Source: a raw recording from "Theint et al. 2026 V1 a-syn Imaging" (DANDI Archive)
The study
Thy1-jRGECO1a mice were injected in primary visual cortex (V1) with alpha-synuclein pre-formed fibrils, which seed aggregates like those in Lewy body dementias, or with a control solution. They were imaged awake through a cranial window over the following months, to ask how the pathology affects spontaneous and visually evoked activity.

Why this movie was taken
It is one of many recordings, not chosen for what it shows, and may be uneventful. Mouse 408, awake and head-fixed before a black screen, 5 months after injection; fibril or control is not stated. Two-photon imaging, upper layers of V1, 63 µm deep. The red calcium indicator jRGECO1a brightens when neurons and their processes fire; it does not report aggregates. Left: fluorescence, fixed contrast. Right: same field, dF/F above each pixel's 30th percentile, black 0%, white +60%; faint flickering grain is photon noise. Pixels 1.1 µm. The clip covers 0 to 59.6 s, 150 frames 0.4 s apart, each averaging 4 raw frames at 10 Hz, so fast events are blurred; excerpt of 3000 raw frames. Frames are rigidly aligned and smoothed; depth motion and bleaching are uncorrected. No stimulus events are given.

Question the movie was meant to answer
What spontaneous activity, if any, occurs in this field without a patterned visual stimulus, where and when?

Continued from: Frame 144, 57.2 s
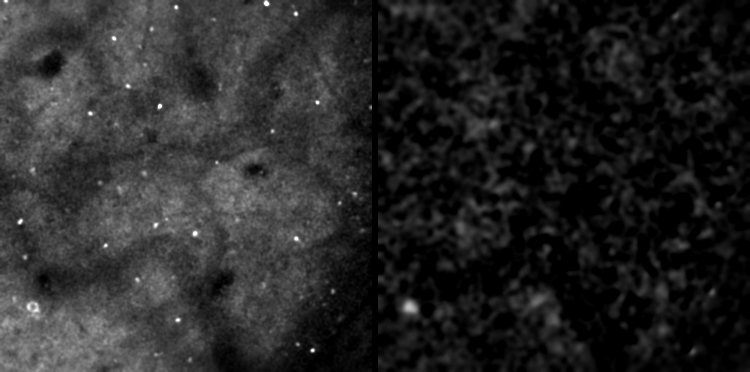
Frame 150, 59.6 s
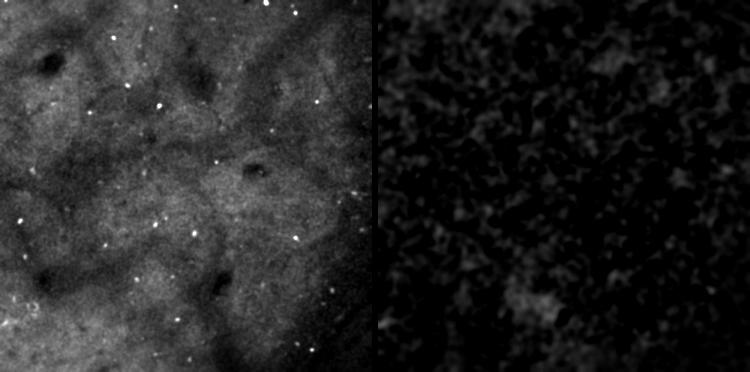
The cell at lower left clears its calcium in this interval. Its dF/F declines from about 32% at 57.2 s to 25% at 57.6 s, 19% at 58.0 s and 10% at 58.4 s, and is at baseline by 59.6 s. A tail of more than three seconds after the peak is far longer than the 110 to 180 ms half-decay measured in Thy1-jRGECO1a mice (PMC6181368), so calcium was slow to clear after a strong burst, or a few later spikes sustained it. The ring returns to its usual resting appearance.

The superficial neuropil has one weak shared rise at 57.6 s, mainly low and left, then stays quiet, as low common input would allow. The patch low and left of centre remains raised, about 60 µm wide and nearly alone at 59.6 s. It has built up slowly, which favours a slow change in focus or baseline over discrete firing, though lasting local neuropil calcium is not excluded.

Across the minute, this field shows recurrent neuropil rises, two strong episodes of firing in one cell near 20 and 56 s, and a few brief events in single fine processes.

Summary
This superficial field, probably layer 1, is mostly neuropil: fine dendrites and axons, probably largely pyramidal, whose jRGECO1a brightens when calcium enters. Many processes receiving the same recurrent, long-range or arousal-related drive would brighten together, and the neuropil did show repeated broad rises, mostly 5 to 12% dF/F and lasting a second or less. Clear ones peaked at 1.2, 5.6, 14.0, 19.6, 20.4, 26.0, 29.6, 34.8, 36.4, 39.6, 45.2, 48.8, 50.0, 51.6 and 55.6 s, the last reaching about 20% and holding near 10% until 56.8 s. Fine structure changed no more across the rises and lulls examined than at other times, and compact bright spots did not brighten with them, so neither depth movement nor a change in detection explains them well.

A ring-like cell at lower left fired twice strongly. It reached 28% at 19.2 s, before the neuropil rose, and 56% at 20.4 s; it then rose at 55.6 s, reached at least 79% at 56.0 s and was back at baseline by 59.6 s. A smaller increase at 14.0 s was probably real. Single fine processes also lit up: a 30 µm line near the centre at 35.2 and 36.4 s, and a short segment left of and below centre at 25.6 to 26.8 s.

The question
The movie answers this largely. Spontaneous activity occurs in three forms: shared neuropil rises throughout the minute, usually across the whole field but sometimes favouring the right (34.8, 36.0 s) or the left (39.6, 46.0, 51.6 s); somatic firing of the lower-left cell near 20 and 56 s; and brief local events in single dendrites or axons. The lower right corner looks quiet mainly because its tissue is dim.

Slow drift in focus is uncorrected, and small depth shifts cannot be excluded. Without running, pupil or stimulus records, the cause of the rises is unknown. Nothing here distinguishes fibril from control tissue.

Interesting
1. The lower-left cell lies unusually shallow for a pyramidal neuron. In Thy1-jRGECO1a mice expression is mainly in glutamatergic pyramidal cells and GABAergic neurons are generally not reached (PMC6181368), so a displaced pyramidal cell or an unexpectedly labelled layer 1 interneuron are both possible. At 19.2 s it fired while the neuropil was quiet, whereas at 20.4 and 55.6 s it fired with the shared rise. Confidence in the firing is high, in the cell type low. A depth stack, post hoc staining for GABA and the full 3000 frames would test this.

2. A small focus below a dark gap, low and right of centre, brightened at 55.6 and 56.0 s, to about 57%, and nearby at 36.0 s. It could be a small cell or process beside a vessel, or movement of the vessel's edge. Confidence is moderate. A vessel dye and faster imaging would separate these.

3. The patch low and left of centre climbed slowly from about 38 s to the end, a patch left of centre faded over the first half minute, and one at upper right crept up from about 46 s. Slow drift in focus is likelier than lasting local calcium, with moderate confidence. Imaging with a calcium-insensitive fluorophore would test it.

